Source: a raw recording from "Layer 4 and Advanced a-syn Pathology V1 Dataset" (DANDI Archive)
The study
Alpha-synuclein preformed fibrils, which seed Lewy-like aggregates, were injected into mouse primary visual cortex (V1), and neuronal calcium was imaged there in living mice, in layer 4 at 3-6 months and, in Thy1-jRGECO1a mice, at an advanced stage (11-13 months).

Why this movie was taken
It is one of many recordings made to follow V1 activity; it was not chosen for what it shows and may be uneventful. Live Thy1-jRGECO1a mouse 1181, 11 months after injection; the file does not say whether it got fibrils or was a control. The run is labelled DG, read as drifting gratings; stimulus times are not stored. jRGECO1a is a red calcium indicator in excitatory neurons, brighter when they fire; it does not label aggregates. Left: fluorescence. Right: rise above each pixel's 30th percentile, 0% (black) to +57% (white); fine speckle is noise, embossed edges are tissue motion. 150 frames, 0 to 59.6 s, an excerpt (raw frames 230-829 of 1500, 10 per second), 4 averaged per frame, aligned and smoothed, so brief events are blurred. No bleaching correction is stated. Scale not recorded; the picture may be rotated or mirrored.

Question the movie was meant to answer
Does fluorescence in this V1 field change during the visual stimulation run, and if so where and when?

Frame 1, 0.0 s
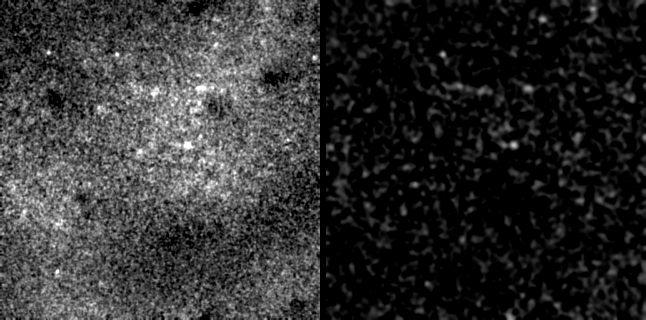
The excitatory neurons of this mouse's primary visual cortex carry jRGECO1a, which brightens when action potentials open voltage-gated channels and calcium enters. In V1 generally, thalamic input reaches layer 4 and spreads to other layers, many pyramidal cells prefer particular grating orientations, and local inhibition keeps firing sparse. A drifting grating would therefore be expected to recruit a subset of cells, with rises over about a second, plus a diffuse rise in the neuropil, the mesh of dendrites and axons. Alpha-synuclein aggregates could disturb this by impairing synapses or killing neurons, but the file does not say whether this animal received fibrils, so its activity cannot be assigned to pathology.

At this moment the network looks quiet. Labelled neuropil gives a grainy, uneven glow with few clear cell bodies, and the dark patches are probably vessels or unlabelled cells. The small bright points may be processes cut in cross-section, or lipofuscin, which autofluoresces in ageing neurons. In the rise map, most of the tissue sits near baseline with noise-like speckle; a faint elongated streak and a few spots beside the bright puncta could be weakly active processes or slight tissue movement. Only recurrence or growth over later frames would separate these.

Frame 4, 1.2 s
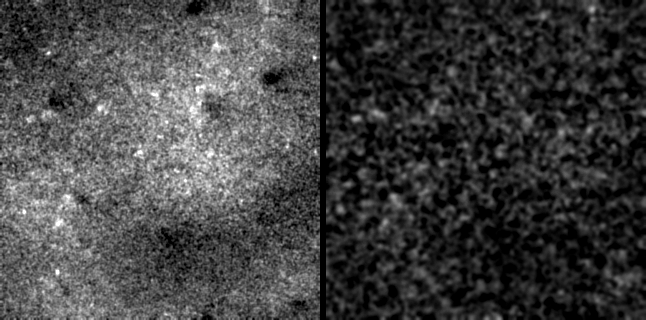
The neuropil brightens diffusely over this second, by roughly 8% of its fluorescence. In the rise map, a mostly dark field at 0 s gives way by 0.8 s to a low, mottled elevation that persists at 1.2 s, without a cell-shaped hotspot. Dim and bright tissue rise by the same fraction, as weak, shared input arriving in many labelled dendrites and axons would produce. A grating response or a change in arousal could drive it, but without stimulus times neither can be assigned.

The small bright puncta behave differently, and for them a slight shift in depth is plausible. The central ones and the faint streak fade, while others emerge beside a dark patch on the opposite flank. The dark patches, probably vessels, also look crisper, though the opening frame is noisier than the rest. The earlier streak and spots therefore look less like sustained activity, though a brief calcium transient decaying in one process remains possible. No neuron shows a convincing somatic response yet.

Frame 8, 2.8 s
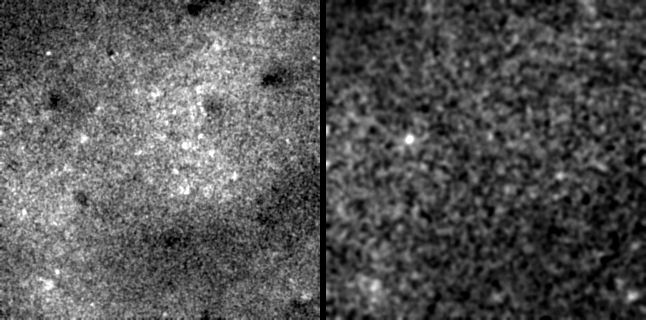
The neuropil pauses and then brightens again, more strongly. The earlier diffuse rise dips only slightly at 1.6-2.0 s, from about 7% to 5.5%, and then climbs to about 15% by 2.8 s, so the second input arrives on top of the first rather than after a return to rest. Elevation spreads over most of the tissue, a little weaker on the flank away from the new bright spot. Shared synaptic input to many dendrites and axons, from a grating or from arousal, would look like this.

At 2.8 s one compact profile stands out sharply, after a faint start at 2.4 s. A burst of calcium entry in a dendrite segment, bouton or small cell profile could be that fast and local. However, the imaged plane may shift too: a small dark spot appears by 2.4 s, the dark patch among the central puncta softens, and several puncta sharpen or emerge. The new profile may therefore have simply moved into focus. A gradual decay in place, with its surroundings unchanged, would favour activity.

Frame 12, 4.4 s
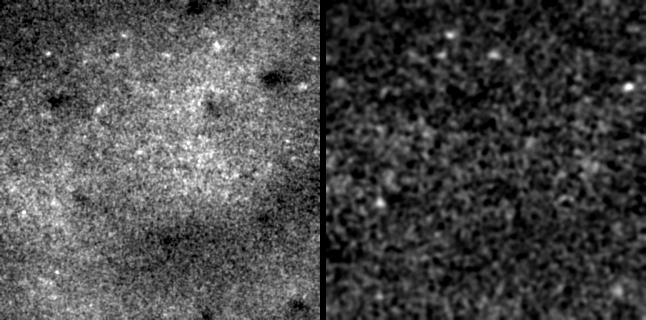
The shared neuropil rise peaks here and begins to fall. It climbs from 2.4 s to a maximum of about 18% at 3.6 s, is still 15% at 4.0 s and has lost nearly half by 4.4 s, leaving a clear elevation in place. A strong volley of common input that weakens without stopping would give this shape. Dim and bright tissue gain almost the same fraction at the peak, which a change of depth would not readily produce.

The profile from 2.8 s does not decay alone in fixed surroundings. It persists at 3.2 s as a neighbour appears beside it, then is nearly gone by 3.6 s while the neighbour brightens; that one is fading by 4.0 s. Both are about twice as wide as the steady bright puncta, so they could be small cell bodies or thick dendrites firing in turn, although an oblique process sliding through focus could also produce this handoff. Meanwhile the central cluster of puncta fades, others emerge far from it, and a dark patch, probably a vessel, sharpens at the margin, so some tissue movement is likely. Neither profile shows a clear cell outline.

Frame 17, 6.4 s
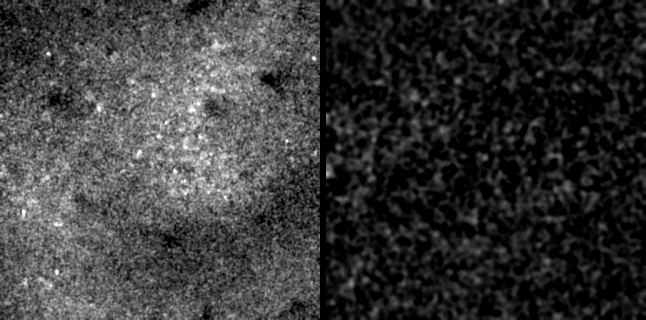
The neuropil keeps a moderate elevation and then lets it go, with no soma showing a convincing transient. After the fall at 4.4 s the tissue stays about 8% up, with a small second crest near 9% at 5.6 s, and drops to about 3% by 6.4 s. This is the tail of the same shared activation, perhaps with a second, weaker volley added, and it is still falling rather than settled.

The puncta may report movement rather than firing. The one near the vessel at the margin is strong through 4.8 s, then fades by 5.6 s. On the opposite flank, one punctum fades as a close neighbour brightens, peaks at 5.2-5.6 s and vanishes from the rise map by 6.4 s, another handoff like the one at 2.8-3.6 s. Meanwhile the central puncta re-emerge without a matching rise above baseline, and the vessel-like patch in the far corner blurs. The tissue may be sliding back toward a commonly sampled depth, though local calcium entry in single boutons or dendrites cannot be excluded. Breathing, suggested earlier, is probably too fast for this seconds-long cycle; posture or slow brain movement fits better.

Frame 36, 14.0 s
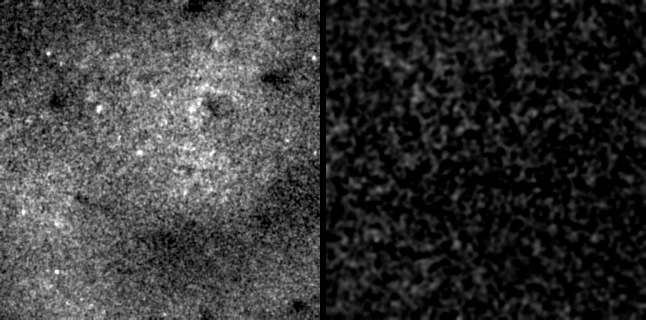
The neuropil comes to rest and then shows weak, shared swells. It is back at baseline by 7.2-7.6 s and lowest at 11.6 s. A weak, diffuse elevation of 3-4% lasts from about 9.2 to 10.8 s, and a slightly fainter one is building at 14.0 s. Shared input could cause these, but two small swells do not establish a grating response.

A round profile near the central group is the best local candidate. It is conspicuous at 8.8 and 10.4 s, with a small rise above baseline, and has faded by 11.6 s, as calcium in a dendrite segment or small cell might. But a close neighbour is elevated at 7.6 s, and the nearby dark patch, a vessel or unlabelled cell, changes outline through 14.0 s, so shifting focus remains possible. A few puncta elsewhere stay bright throughout. In other mice, jRGECO1a itself collects in lysosomes as bright, unresponsive puncta [PMC4846379], which would look like this; lipofuscin or processes running along the optical axis are alternatives. No soma shows a convincing transient.

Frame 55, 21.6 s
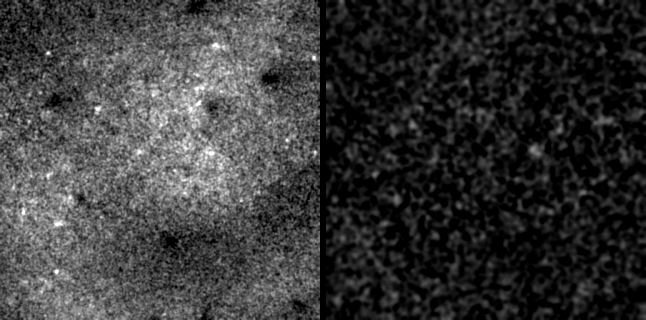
The neuropil continues its weak, shared fluctuations, and their timing is becoming regular. The swell that was building at 14.0 s crests near 14.4 s; another is high at 17.6 s, crests at 18.0 s and gives way to a low at 19.2 s; a further one is building at 21.6 s. With the swell that crested at 10.4 s, these lie close to 4 s apart, although each is only 3-5% of the fluorescence. Repeated grating presentations would produce such even spacing. Slow arousal or movement is usually less regular, but a few small swells cannot yet decide between them.

One punctum in the central group stands out slightly above baseline at 21.6 s, as a dendrite segment or bouton admitting calcium might. It was already visible in the fluorescence at 16.4, 19.2 and 20.4 s, so it did not newly appear, but at the same moment the nearby vessel-like patch looks smaller and a dark spot in the dim tissue sharpens. A slight depth shift therefore remains at least as plausible as firing. No soma shows a convincing transient.

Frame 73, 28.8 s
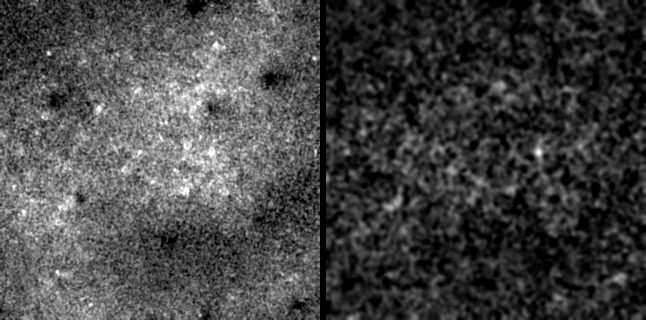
The neuropil crests again near 22.4 s, falls to a low at 23.6-24.0 s, then brightens from 25.2 s and stays elevated through 28.8 s. The crest at 22.4 s and the first maximum of the longer elevation, at 26.0 s, keep the roughly 4 s spacing; further maxima near 27.2 and 28.8 s fill the gap that had followed earlier crests. The dimmest tissue gains about the same fraction as the rest. Repeated grating input with a change in arousal added could sustain this, though neither is recorded.

Small processes now give better candidates for local calcium entry. The round profile seen at 8.8-10.4 s flares from 22.8 s, peaks at 23.2 s and is still above its surroundings at 24.0 s, after the neuropil has fallen, while the larger vessel-like patches hardly change. Three separate profiles stand out together at 27.6 s after being inconspicuous at 26.4 s, and have largely faded by 28.8 s. Dendrite segments, boutons or small cells driven by common input would do this, but faint streaking near one of them suggests movement too. The punctum from 21.6 s is elevated again at 28.8 s at nearly the same site, consistent with repeated firing or returning focus. No clear soma responds.

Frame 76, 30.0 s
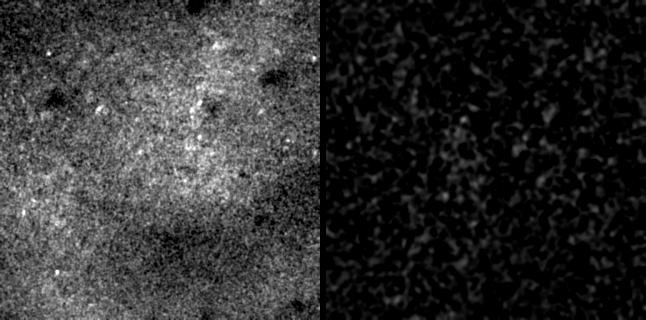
The neuropil's shared elevation ends here: it is still high at 29.2 s, weaker at 29.6 s and near baseline by 30.0 s. Lasting about four seconds and falling in under one, it resembles common input that stops. In V1 neurons of other Thy1-jRGECO1a mice the indicator's signal halves in 0.11-0.18 s [PMC6181368], so the indicator can follow such a fall, and the averaging here blurs anything faster. Whether a grating or arousal drove it is not shown.

Local signals collapse at the same time. The repeatedly elevated punctum in the central group weakens by 29.6 s and is lost by 30.0 s. Another small profile on the other side of that group flares at 29.2 s, leaves a faint trace in place at 29.6 s and is gone by 30.0 s, as a dendrite segment or bouton clearing calcium might.

The plane may shift too: one small dark spot fades and another emerges by 30.0 s, while new puncta appear near the margin. Defocus may therefore account for part of the local turnover. No soma clearly responds.

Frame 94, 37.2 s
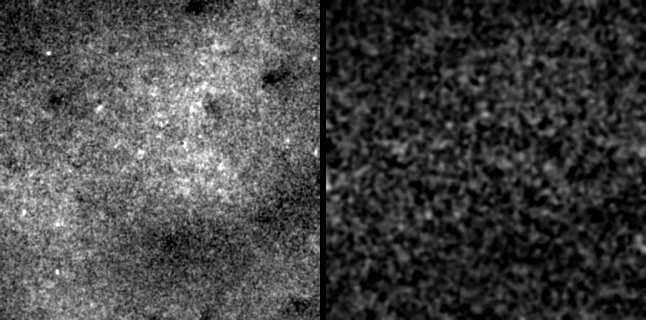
The neuropil drops to its lowest level so far, then recovers unevenly into a new shared rise. Almost the whole field is at or below baseline at 31.2 s, about 7% under it, so the fall at 30.0 s went further than the end of the preceding elevation. Withdrawn input and inhibition could lower calcium this way. The steady bright puncta do not dim with the tissue, which speaks against blood absorbing more light or a loss of focus as the main cause. A faint rise near 33.2 s subsides by 34.8 s. After 36.8 s, elevation spreads across nearly the whole tissue by 37.2 s without a cell-shaped focus, as shared input from a grating or arousal could produce.

Small processes rise before this. A short profile far from the dim tissue peaks at 32.8-33.2 s, is still elevated at 33.6 s and not at 34.8 s; another, beside the central vessel-like patch, stands out at 36.0 s but not at 37.2 s. Local calcium entry is possible, though puncta also change around them. No soma clearly responds.

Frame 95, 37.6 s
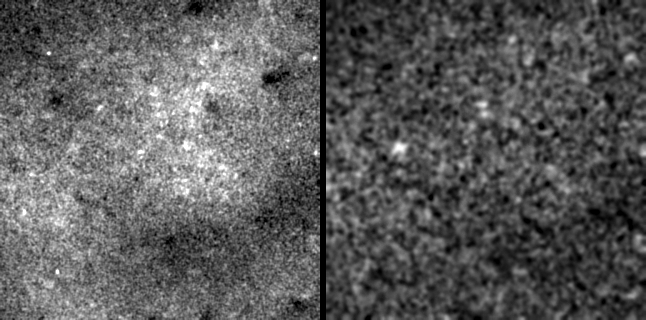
The neuropil's shared rise strengthens sharply, doubling from about 8% at 37.2 s to about 17% across the whole field 0.4 s later, with the dimmest tissue gaining the same fraction as the rest. A common volley reaching many dendrites and axons, from a grating or from arousal, could recruit calcium this quickly.

Small processes rise with it. One compact profile on the flank away from the central vessel-like patch becomes the strongest local signal, and two adjacent puncta in the central group also brighten. All three sites were already faintly elevated at 37.2 s, so they seem to intensify in place, which favours calcium entry. The flank profile lies where the second of the two neighbours lit up at 3.2-3.6 s, during the other very large shared rise. It is about twice as wide as the steady puncta, so it could be a small cell body or a thick dendrite driven by the same strong input.

Focus is not fixed, however: several bright puncta elsewhere dim or vanish in the fluorescence while another emerges in the central group, though the larger vessel-like patches barely change. A depth shift may therefore contribute to those. Without a clear outline the flank profile cannot be called a soma.

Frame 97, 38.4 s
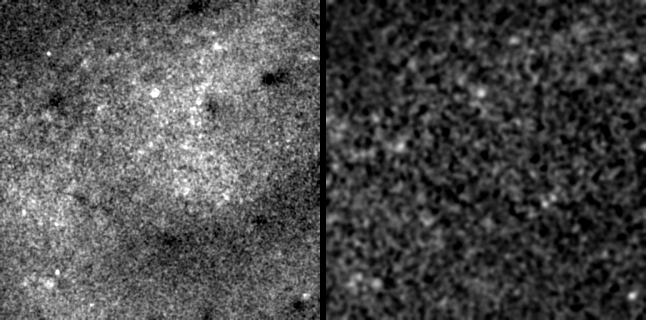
The neuropil's shared rise reaches its maximum, about 18%, at 38.0 s and is falling by 38.4 s, when about 11% remains. It is much briefer than the elevation that ended at 30.0 s, but twice as strong. A brief common volley followed by calcium clearance could do this. The plane may also shift slightly, as the vessel-like patch near the margin becomes more compact and new puncta emerge near two corners of the field.

The two adjacent central puncta lose their rise while a third, just beyond them and already faintly visible in fluorescence, joins at 38.0 s and alone stands out at 38.4 s. This ordered handoff suggests an oblique process sliding through focus, weakening my preference at 37.6 s for calcium entry at that pair, although sequential firing of boutons remains possible. The compact profile on the flank instead stays bright at 38.0 s and is weakening in place at 38.4 s along with the neuropil, making it the better calcium candidate. No clearly outlined soma responds.

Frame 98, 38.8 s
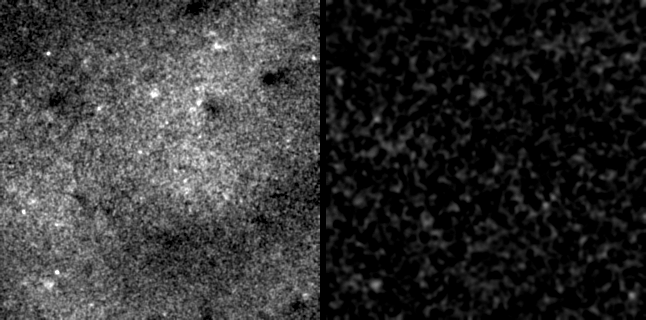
The neuropil finishes returning to near baseline, losing the moderate elevation that remained at 38.4 s across almost the whole field. From the maximum at 38.0 s the fall takes about 0.8 s. A withdrawn common input followed by calcium clearance would fade in this way, whether a grating or arousal had driven it.

Several small profiles outlast it. The bright round profile near the central vessel-like patch and one in a cluster near a far corner still stand as far above their surroundings as at 38.4 s; one near the opposite corner has weakened and leaves a faint rise at the same site. The round profile also flared just after the neuropil crest of 22.4 s, so it may be a dendrite or small cell that keeps firing, or clears calcium more slowly, after the common volley. Larger vessel-like patches keep their positions and outlines, so lateral movement is unlikely to explain the fall. A small depth shift still could contribute to the local signals, because a punctum beside the central patch sharpens and a few others emerge without matching rises. No soma clearly responds.

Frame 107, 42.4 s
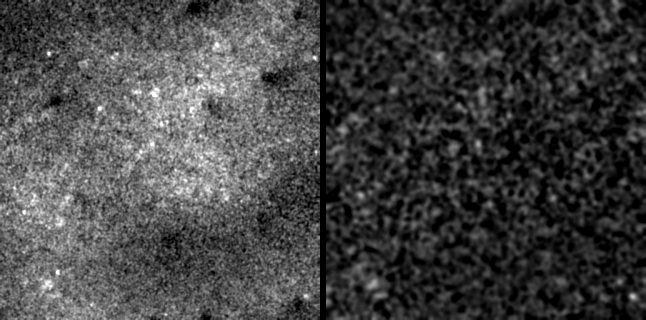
The neuropil sinks below its level at 38.8 s, then recovers into a new shared rise. Almost the whole field is at or below baseline at 39.2 s and stays low through 40.8 s. This second trough after a strong shared rise, like the one at 31.2 s, would fit withdrawn input with inhibition; the steady bright puncta again do not dim, so more absorption by blood is a weak explanation.

From 41.2 s the elevation builds through 41.6 s to cover most of the tissue by 42.4 s, at about 8%. That is slower than the jump at 37.6 s, as gradually recruited input or changing arousal might produce. It comes a little over 4 s after the maximum at 38.0 s, in line with the spacing seen earlier, so repeated gratings remain a good candidate.

Local signals also come and go. The round profile near the central vessel-like patch weakens after 39.2 s and the far-corner cluster after 40.0 s, and both return by 42.4 s. Other puncta on the flank are brightest at 40.0-41.2 s, during the quiet phase, and then dim. Such opposite timing could mean a focus that cycles, or separate processes firing out of step. No soma clearly responds.

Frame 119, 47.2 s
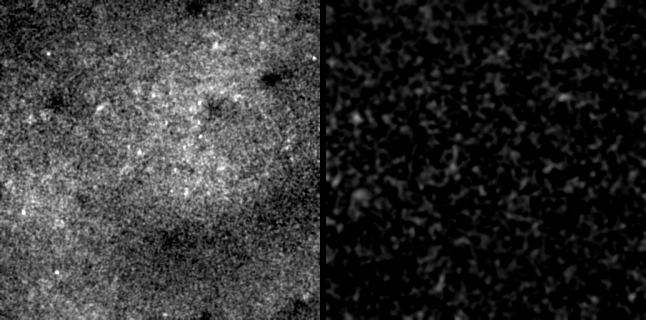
The neuropil completes another cycle of shared activity. The rise at 42.4 s has faded by 43.2 s and is lowest near 43.6-44.0 s; a broad elevation returns by 44.8 s, strengthens through 45.6 s to a maximum of about 10% at 46.0 s, weakens at 46.4 s and is gone by 47.2 s. Renewed common input followed by calcium clearance could produce this. The maxima at 38.0, 42.4 and 46.0 s again lie close to 4 s apart, which fits a repeated stimulus better than freely varying arousal, although their sizes and shapes differ.

Small processes follow this only loosely. Two neighbouring central puncta peak at 42.8-43.2 s as the neuropil falls, and a profile far from them flares at 44.8-45.6 s, within the next rise but before its maximum, as boutons or dendrite segments with their own timing might. One site on the flank rises at 44.0 and 47.2 s, when the neuropil is low, which may instead mark a depth the tissue revisits.

A faint, rounded patch larger than the puncta appears at 47.2 s. It could be a soma, but one weak frame without a clear cell outline is not a response.

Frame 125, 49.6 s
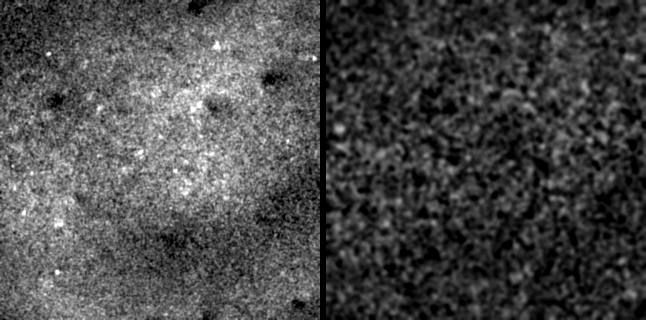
The neuropil remains quiet for about a second and a half, reaching a low at 48.4 s, and then enters another shared rise. Elevation is still absent at 48.8 s, but spans most of the tissue at 49.2 s and reaches about 10% by 49.6 s, with the dimmest region gaining the same fraction as the rest. Common input recruiting many dendrites and axons could produce this fast onset, closer to the jump at 37.6 s than the slower build before 42.4 s. It begins close to 4 s after the previous elevation started, so a repeated grating now looks more likely than arousal alone.

The imaged depth may change slightly at the same time. The vessel-like patch on the flank is diffuse at 48.8 s and becomes compact and darker by 49.6 s, while a curved streak develops beside the central patch. Movement may explain such local changes, but not readily an increase shared evenly by the whole field.

The rounded patch from 47.2 s lingers faintly at 47.6 s and is lost by 48.4 s without gaining a cell outline, so it remains unproven as a soma.

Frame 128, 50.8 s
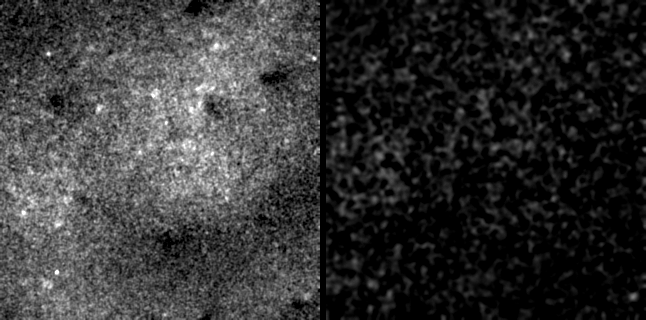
The neuropil's shared rise peaks and ends here. It strengthens across the whole tissue to about 13% at 50.0 s, has lost a third of that at 50.4 s and drops close to baseline by 50.8 s, with a faint remainder on the flank away from the central vessel-like patch. About 1.5 s of elevation with a rapid fall again fits a brief common volley followed by calcium clearance, and the maximum comes 4 s after the last one.

Small processes peak at slightly different times. A punctum at the margin of that flank is high through 50.0 s and weakening at 50.4 s. The round profile in the central group and another beside the far-corner vessel-like patch are strongest at 50.4 s, then dim in place, as small cells, boutons or dendrite segments responding slightly late might. The curved streak fades and two vessel-like patches change outline by 50.8 s, so a small depth shift may affect these local signals; it need not explain the shared decline, because the steady bright puncta hardly change. No soma clearly responds.

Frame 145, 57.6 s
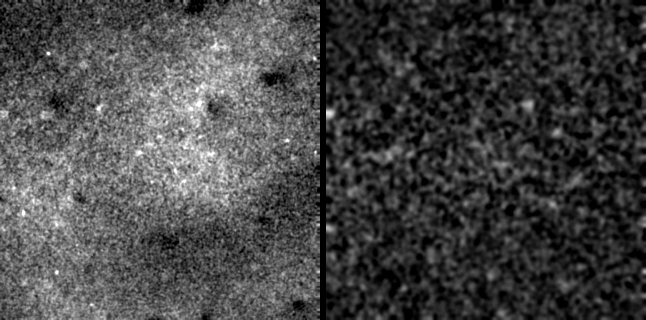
The neuropil goes through another shared rise and fall, then begins a further rise. Elevation is sparse at 52.0 s, broader at 53.2 s and covers the whole tissue at 54.4 s, before collapsing by 55.2 s. It stays low at 56.4 s and is widespread again at 57.6 s, with the dimmest tissue gaining as much as the rest. A gradual build followed by a fall within 0.8 s fits recruited common input that is then withdrawn. The maximum at 54.4 s comes about 4 s after that at 50.0 s, extending the run of evenly spaced rises that a repeated grating would give; arousal may still set their size.

One small profile within the dim tissue is elevated at the same site from 51.6 to 53.6 s and gone by 54.4 s, while the neuropil is still climbing. A bouton or dendrite segment firing independently could do this. However, the neighbouring dark patch blurs between 52.0 and 53.2 s, so a depth shift may contribute. At 57.6 s the punctum beside the central vessel-like patch rises again, consistent with either repeated firing or returning focus. No soma clearly responds.

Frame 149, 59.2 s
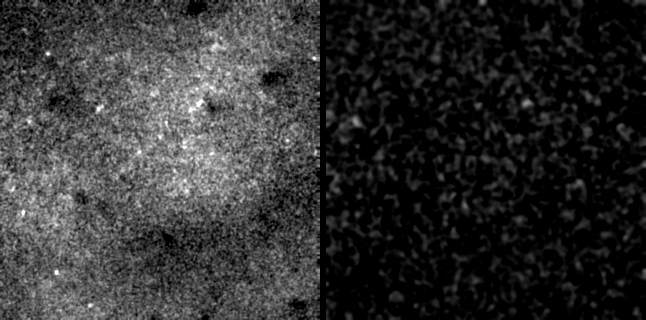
The neuropil's last shared rise in this excerpt peaks at about 12% across the whole tissue at 58.0 s, weakens at 58.4 s and is at baseline by 59.2 s. A brief common volley followed by calcium clearance would fit.

One elongated profile in the central group brightens at 58.0-58.4 s, is fading near the same site at 58.8 s and is gone by 59.2 s, as a dendrite segment or bouton might. Other puncta ignore the neuropil. One at the margin fades by 58.8 s as its neighbour, rising since 58.4 s, strengthens. The punctum beside the central vessel-like patch weakens at 58.0-58.4 s and regains its rise by 58.8-59.2 s, as that patch shrinks. Both could reflect shifting focus, weakening the case for repeated firing there.

Overall, fluorescence changes mainly as field-wide neuropil rises of unequal size but even timing: from 10.4 s onward a maximum falls close to every fourth second. A repeated stimulus is the simplest source of such a clock. Stimulus times are missing, so this remains an inference, and nothing here can be assigned to pathology.

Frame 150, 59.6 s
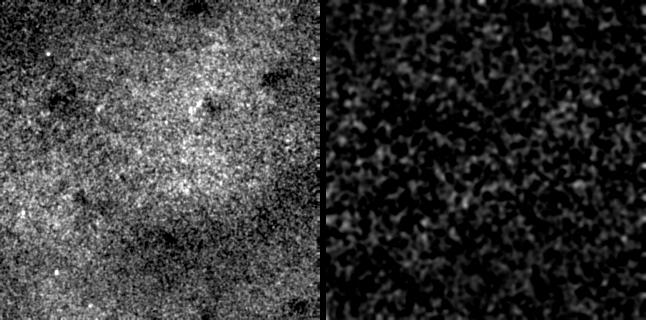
The neuropil stays near baseline, with only a faint, patchy lift of about 2% above its level at 59.2 s. The lift is no larger than earlier flicker and has no cell-shaped focus. It could be the start of another shared rise, but the excerpt ends before that can be tested, so 58.0 s remains the last clear one.

Several small processes dim while the neuropil does not fall. The margin neighbour that was strongest at 58.8 s and already fading at 59.2 s is gone, the one beside the central vessel-like patch loses its rise, and a bright punctum between them weakens in fluorescence. Calcium clearing from individual boutons or dendrite segments could do this. Meanwhile the vessel-like patch on that flank looks broader and darker, so a small depth shift may also contribute, although this last frame is noisier than the others. Two puncta elsewhere stay bright, as lysosomal jRGECO1a, lipofuscin or processes along the optical axis would. No soma clearly responds.

